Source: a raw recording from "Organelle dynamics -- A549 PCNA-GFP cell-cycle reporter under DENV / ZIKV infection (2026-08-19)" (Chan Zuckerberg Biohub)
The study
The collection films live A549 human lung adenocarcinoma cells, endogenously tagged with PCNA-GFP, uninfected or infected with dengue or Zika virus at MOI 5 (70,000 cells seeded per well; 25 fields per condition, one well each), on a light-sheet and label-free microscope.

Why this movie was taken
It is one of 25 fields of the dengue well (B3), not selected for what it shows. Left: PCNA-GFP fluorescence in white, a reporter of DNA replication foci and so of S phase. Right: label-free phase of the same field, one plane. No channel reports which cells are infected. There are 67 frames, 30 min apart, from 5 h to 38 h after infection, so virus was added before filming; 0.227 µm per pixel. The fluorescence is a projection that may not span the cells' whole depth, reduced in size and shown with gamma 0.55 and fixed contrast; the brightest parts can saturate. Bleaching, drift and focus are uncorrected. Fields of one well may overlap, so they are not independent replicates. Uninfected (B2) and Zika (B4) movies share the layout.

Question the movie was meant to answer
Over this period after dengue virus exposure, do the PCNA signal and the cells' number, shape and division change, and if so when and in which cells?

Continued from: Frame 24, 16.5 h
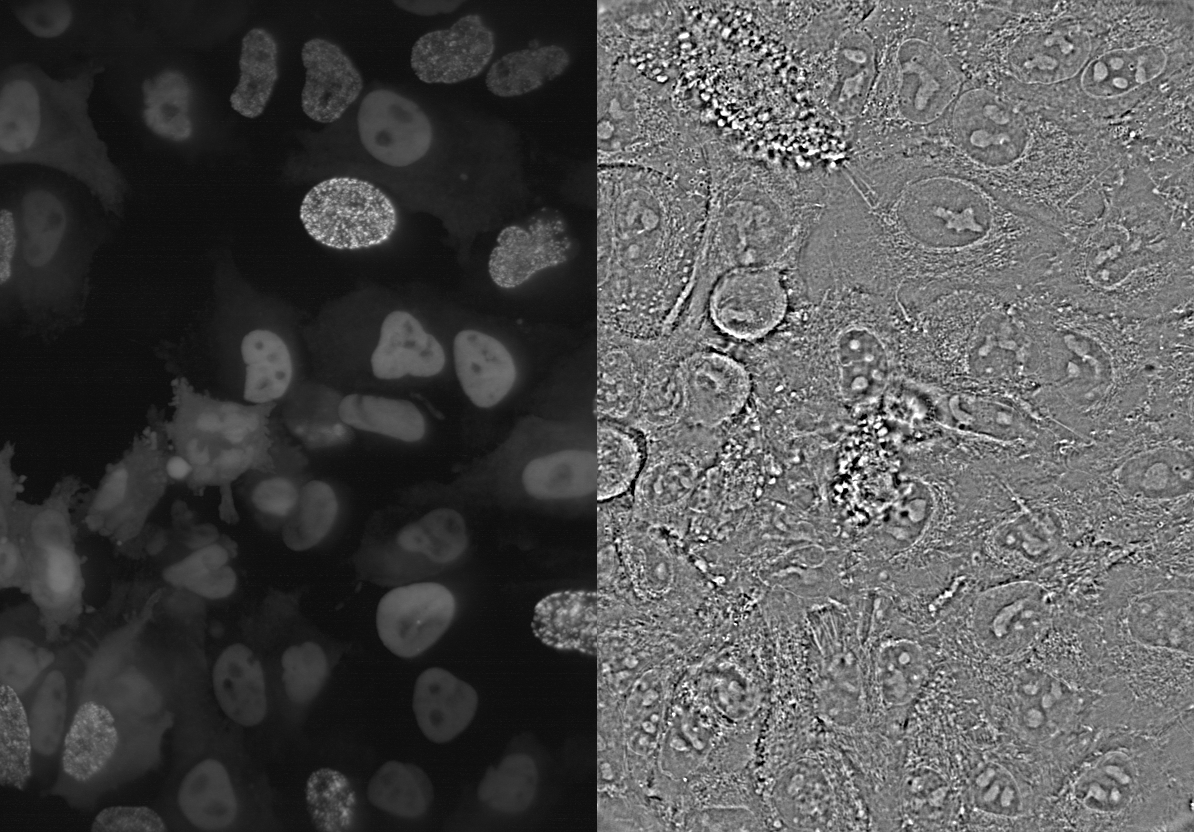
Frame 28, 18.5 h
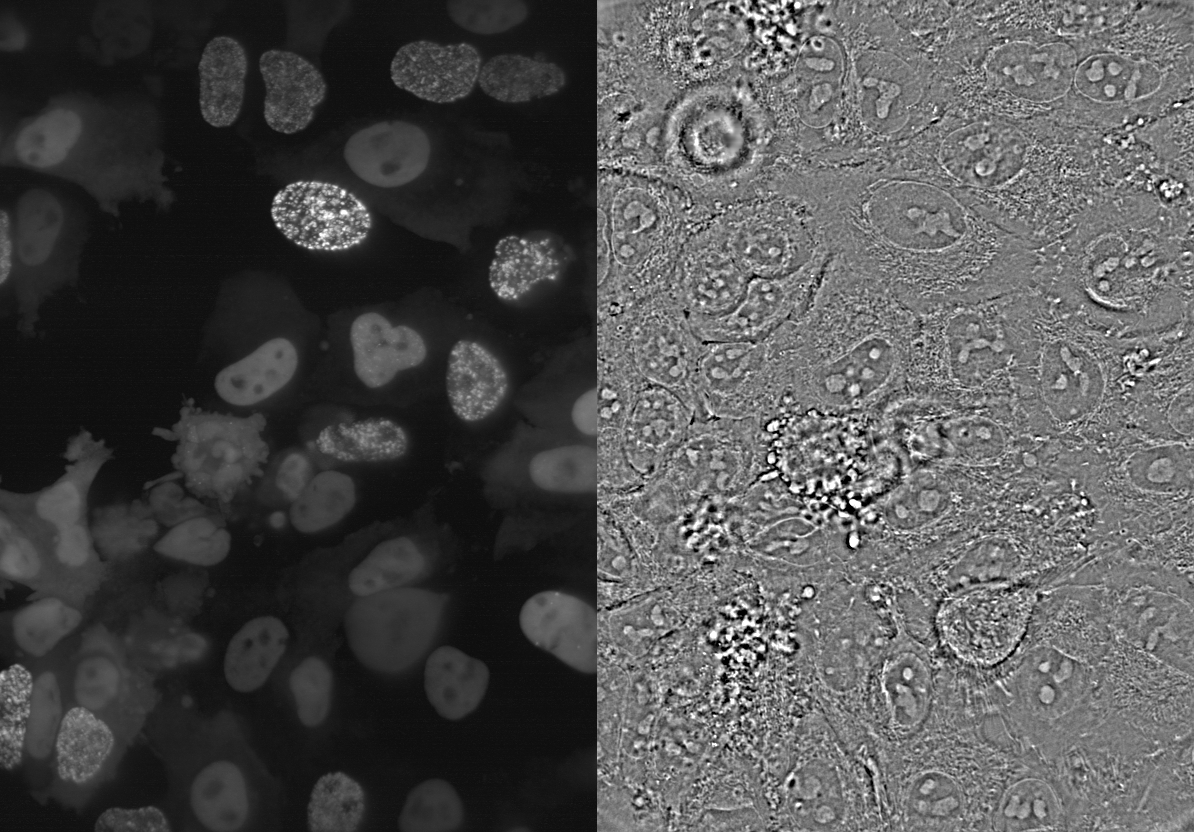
Death is now focal but growing, while surviving neighbours keep replicating and dividing. The upper-left cell that collapsed in S phase contracted into a blebbing ball with condensed PCNA by 17.5 h, then a smooth sphere by 18.0 h, which fits apoptosis. Its PCNA vanished in that same half hour, so either the membrane leaked or the sphere lifted out of the imaged depth. The condensed nucleus near the centre shrank further. The ragged cell left of centre contracted as its PCNA masses blurred together, which could be stress or early death, and new granular collapses below it are probably dying cells. Dengue remains only a possible cause.

Among survivors, the elongated nucleus beside the dying cell and a right-hand nucleus gained foci by 18.5 h, entering S phase, while the crescent nucleus above stays smooth. The coarse right-edge nucleus unloaded its clamps between 17.5 and 18.0 h. A bright lower-right nucleus has broken down as its cell rounds for mitosis.

The PCNA-poor cells mostly respread, and one rounded by 17.5 h and cleaved by 18.0 h, so weak PCNA signal does not reliably mean quiescence, as I first suggested.

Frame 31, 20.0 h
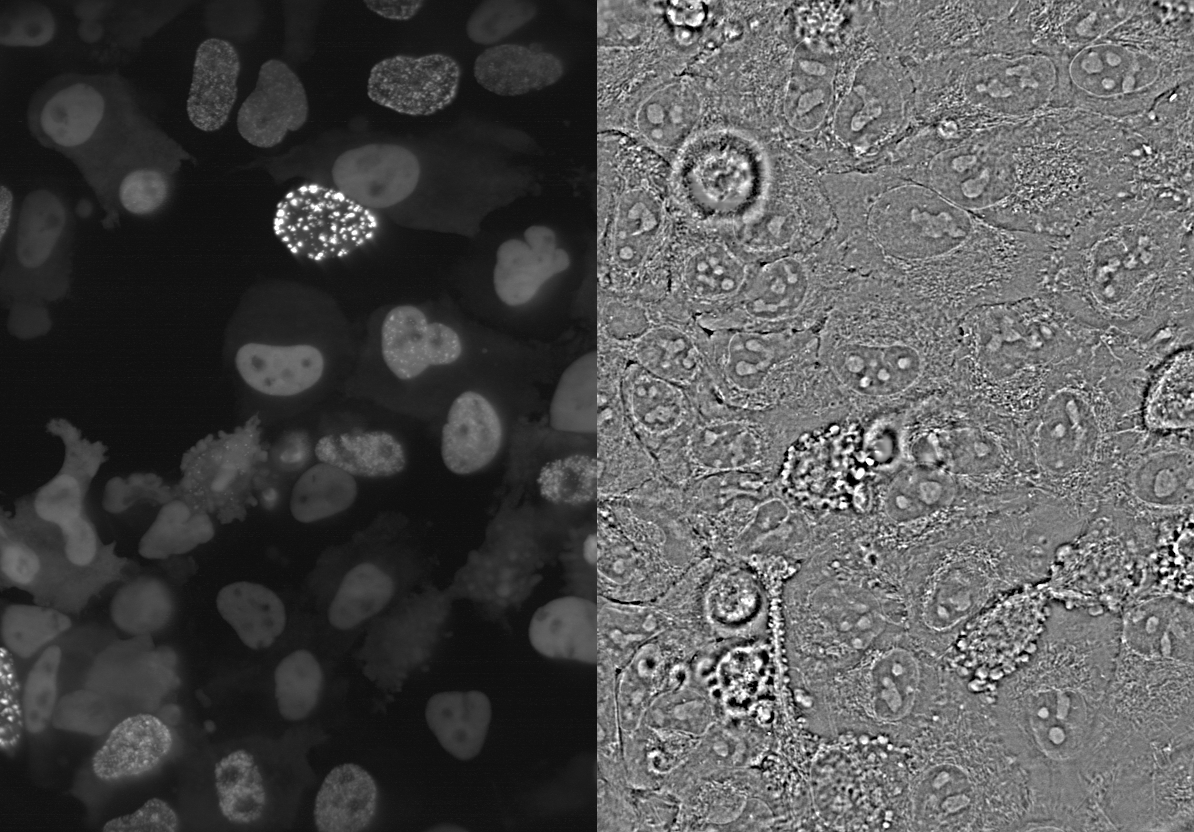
Death and division continue side by side. The mitotic lower-right cell cleaved by 19.0 h, and its daughters are respreading, still blebbing with PCNA throughout. A right-edge cell is rounding, probably for mitosis.

The lobulated upper-right nucleus still carried coarse foci at 19.0 h but was smooth by 19.5 h, so its abnormal shape did not prevent S-phase completion. Near the top, another nucleus condensed its foci into fewer, brighter clusters, a late-S pattern. The heart-shaped central nucleus is gaining faint foci, probably beginning S phase.

The upper-left sphere shows a compact PCNA body again at 20.0 h, so its earlier disappearance was probably the dead cell lifting out of the imaged depth, not leakage. At the lower left, one granular collapse became a smooth sphere by 19.5 h, repeating that rounding; its neighbour is now dense and vesiculated. The ragged cell keeps blebbing without recovering. Near the bottom, a smooth nucleus became patchy with PCNA foci by 19.0 h, and its cell looks granular by 20.0 h, so replication and early chromatin collapse both remain possible. Dengue's role is untested here.

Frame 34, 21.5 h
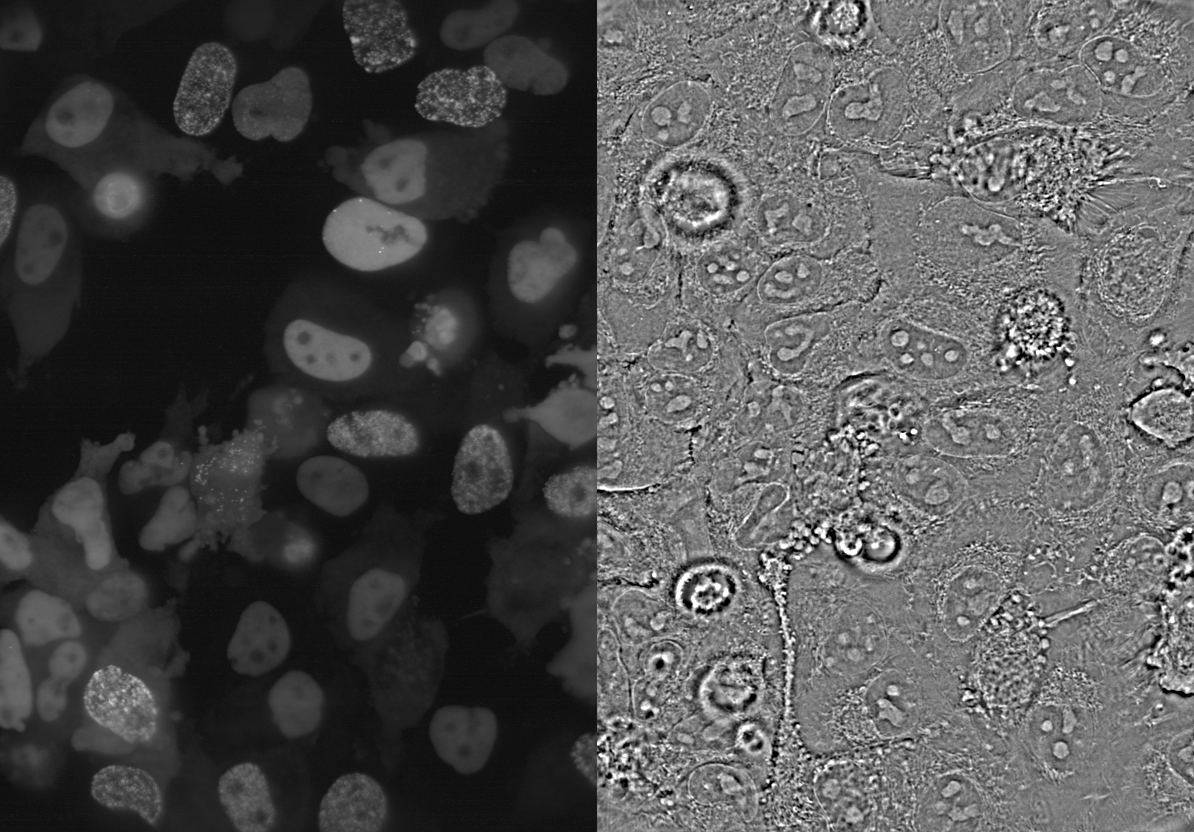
Death now takes a cell that had apparently just started replicating. The heart-shaped central nucleus, with faint early foci at 20.0 h, condensed into a jagged mass by 20.5 h and broke into unequal PCNA-containing bodies by 21.0-21.5 h, while its cell shrank into a blebbing ball. This fits apoptosis, and resembles the earlier upper-left S-phase death. Two cases do not show that replication makes cells vulnerable, nor that dengue is the cause.

Nearby, the bright late-S nucleus unloaded most clamps within 30 minutes; released PCNA filled the nucleoplasm and the last dots dwindled by 21.5 h as it approached G2. It entered S phase at 5.5 h, so replication took about 15 h. The cell above retracted abruptly by 21.5 h, its nucleus indented but intact, so it is probably stressed or dying. A right-hand nucleus sharpened its foci, advancing in S phase. The right-edge cell was a smooth PCNA-filled sphere at 20.5 h and has flattened by 21.5 h with PCNA throughout, so it has probably left mitosis.

The ragged cell now holds scattered PCNA puncta without a clear nucleus; they could be replication sites in a fragmented nucleus, damage-associated PCNA or aggregates. The patchy bottom nucleus stayed intact and its cell flat, favouring replication over collapse.

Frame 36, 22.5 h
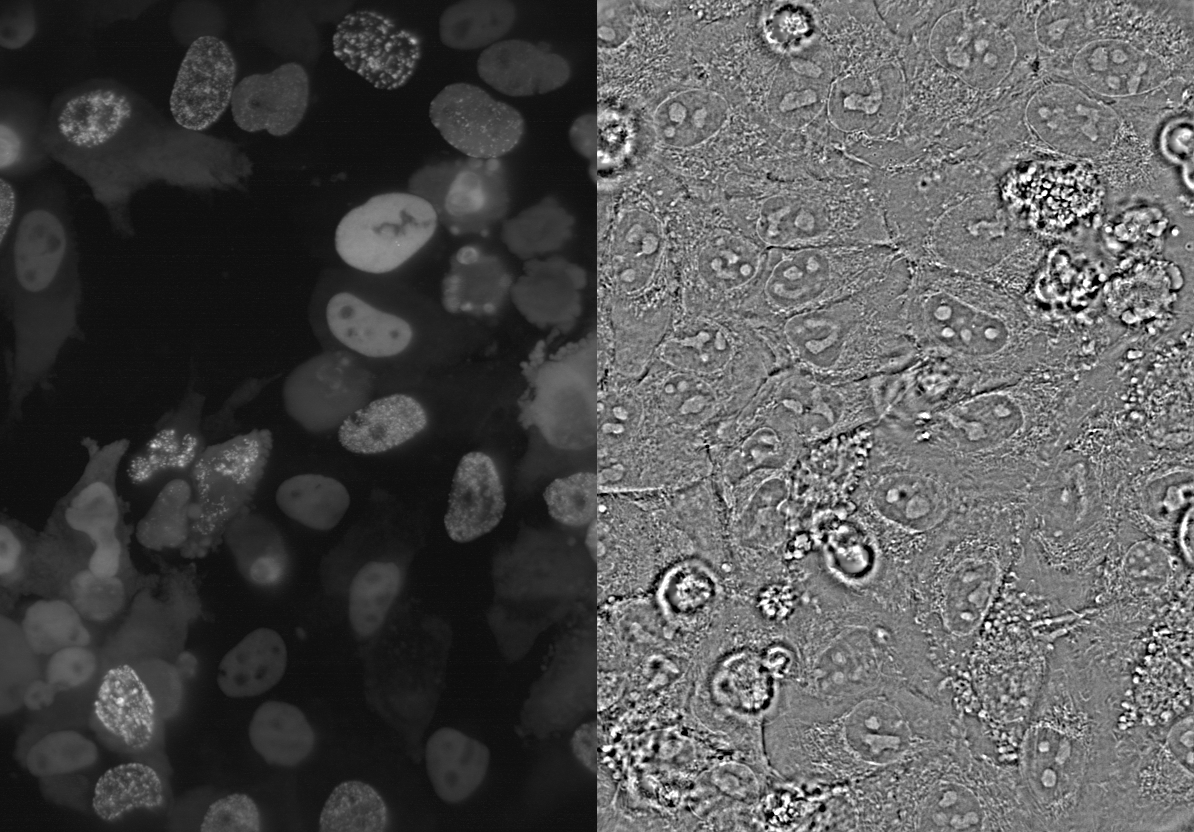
Death and proliferation now run side by side among neighbouring cells. The cell that retracted by 21.5 h contracted into a compact, granular mass by 22.0 h. Its PCNA then resolved into condensed, lobulated bodies, so it was probably entering apoptosis. The heart-shaped nucleus's remains dispersed further. Just to their right, the cell with the lobulated nucleus that finished S phase by 19.5 h released its PCNA and rounded by 22.0 h, then cleaved into two blebbing daughters by 22.5 h. Neither its misshapen nucleus nor nearby death has blocked its mitosis, and its G2 lasted about 2.5 h.

The upper-left nucleus went from smooth at 21.5 h to densely focal by 22.0 h, probably S-phase entry. An upper-right nucleus abruptly lost its coarse foci by 22.0 h but still holds fine ones, so S phase is not clearly over. The nucleus above it sharpened into coarse late-S clusters.

Beside the ragged cell, a lobulated nucleus filled with bright foci as that cell's own puncta brightened and clustered. Some may be replication foci in a misshapen nucleus, though damage-associated PCNA or aggregates remain possible. Dengue's contribution is still untested.

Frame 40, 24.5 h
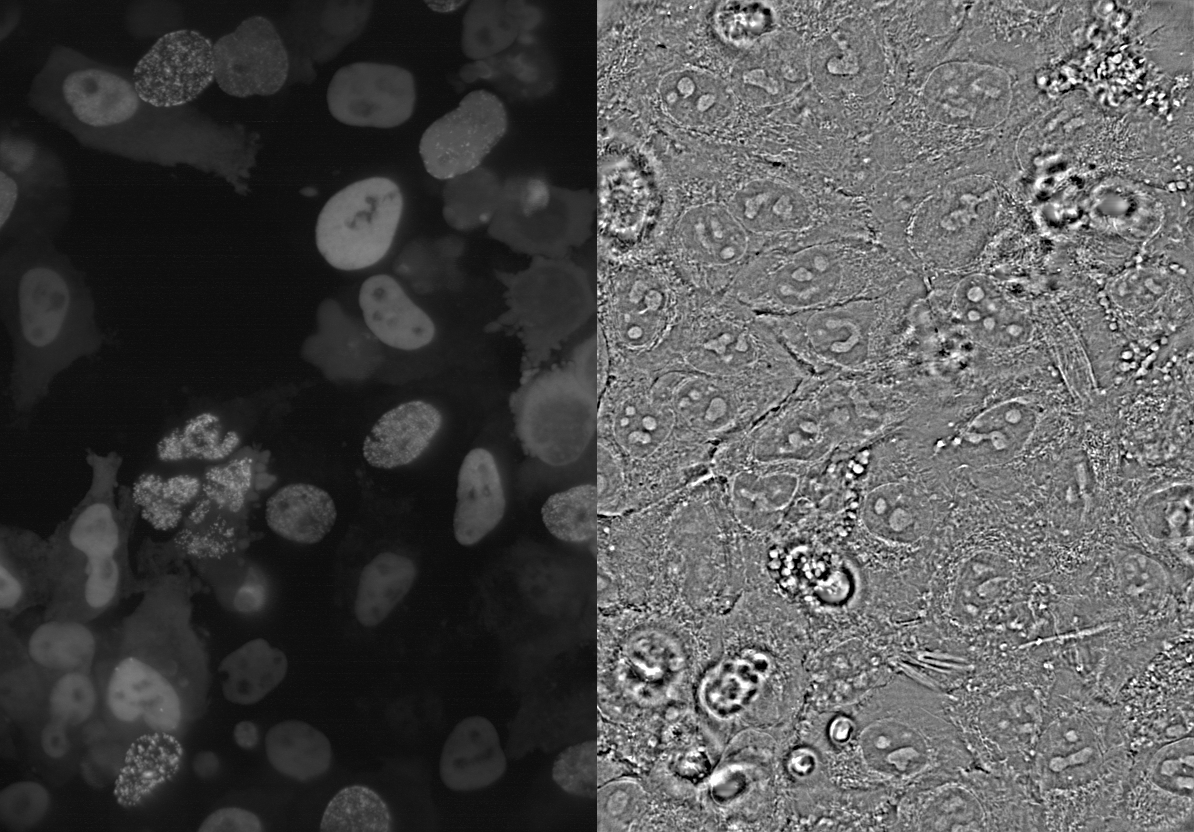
Replication and death both continue, and the misshapen nuclei left of centre look alive. The smooth nuclear mass beside the lobulated one filled with foci by 23.0 h, and the ragged cell's puncta resolved into compact bodies with similar dense foci. The lobulated and smooth nuclei trace back to the abnormal division of 9.5 h; if they share one cytoplasm, near-synchronous S-phase entry would follow. The ragged cell came from the 11.5 h division. I favour replication, though damage-associated PCNA remains possible.

At the upper right, a nucleus whose foci had faded since 20.5 h became speckled again at 23.5 h, shrank by 24.0 h as its cell turned granular, then fragmented, probably by apoptosis. Its speckles could be resumed replication or early chromatin collapse.

The daughters cleaved at 22.5 h have flattened, yet PCNA still fills them and their nuclei are hardly brighter than the cytoplasm. Daughters cleaved at 10.5 h had bright nuclei within an hour, so import or nuclear rebuilding may now be impaired.

Elsewhere, the top late-S nucleus cleared by 23.5 h. The lower-left one concentrated its PCNA into a few large clusters at 24.0 h, then unloaded them by 24.5 h. A central nucleus entered S phase. Dengue's role remains untested.

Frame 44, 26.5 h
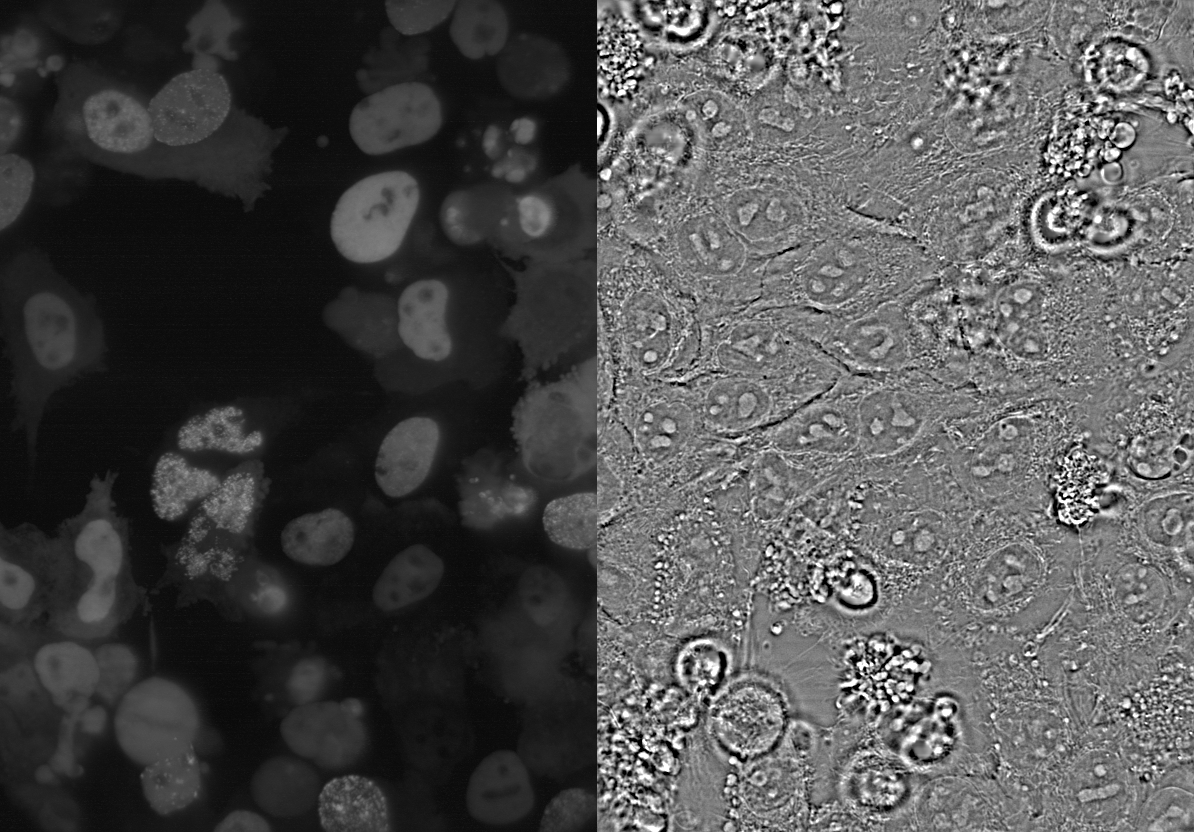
Death is accelerating, and no longer looks tied to S phase. The upper-right nucleus, which had held only fine foci since 22.0 h, coarsened them until 26.0 h, then broke into rounded PCNA-containing bodies by 26.5 h, so its cell probably died by apoptosis with replication unfinished. At centre right, though, a nucleus that had lost its foci by 24.5 h, and so was probably in G2, collapsed: its cell retracted at 25.5 h and was a granular mass with condensed PCNA by 26.0 h. A lower-central cell rounded, then became granular, and several PCNA-poor cells along the top and lower left collapsed in phase. Delayed viral cytopathic effect is plausible, but nothing here marks infection.

Survivors keep cycling. One central nucleus lost its foci by 26.0 h, entering G2. Another's faded to a mottled pattern only about three hours after S-phase entry, too soon for normal completion, so replication may have faltered. The large smooth lower-left nucleus broke down after 26.0 h; its round cell now has a faint band, probably a metaphase plate.

The misshapen nuclei have kept dense foci together for two more hours without collapsing, supporting coordinated replication.

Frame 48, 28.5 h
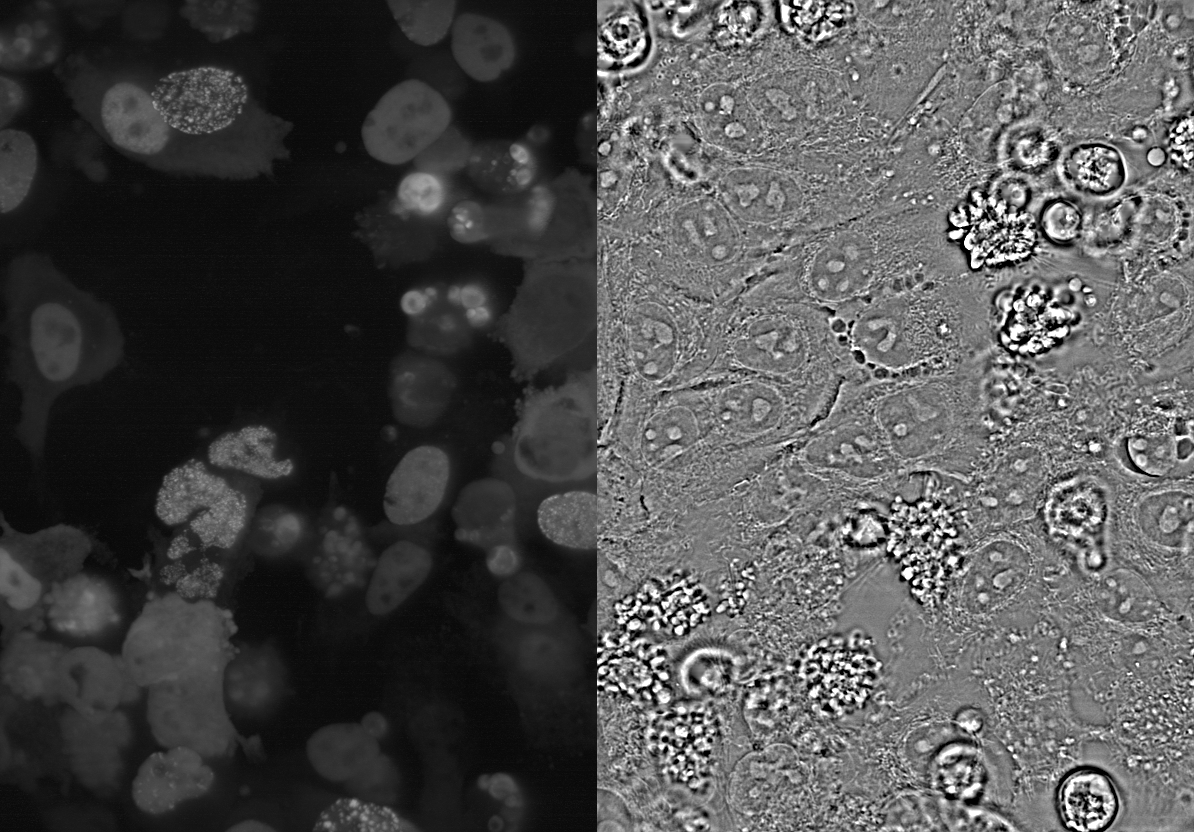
Death now sweeps through cells whatever their stage, although most nuclei with dense replication foci survive. At least five collapse. An elongated lower-left nucleus and a lower-right one, both smooth, go by 27.0 h. The crescent nucleus, smooth since filming began, condenses by 27.5 h and fragments by 28.0 h. The large bright one above it, which finished S phase about seven hours ago without dividing, goes by 28.0 h. A central one that entered S phase at 23.5 h and had just lost its mottled foci lobulates at 28.0 h and fragments by 28.5 h. Their cells bleb into granular masses; the lower-right one is already a smooth sphere. This abrupt sequence fits apoptosis. The clustering in time suits a delayed viral effect; uninfected fields filmed the same way stay flat now, so light stress alone is an unlikely cause.

The lower-left metaphase cell was two blebbing lobes by 27.0 h and is respreading, with PCNA still throughout. In the upper-left and bottom nuclei, foci brighten and coarsen as S phase advances, and the misshapen nuclei keep theirs. Many central PCNA-poor cells stay flat with intact nucleoli, so susceptibility is uneven.

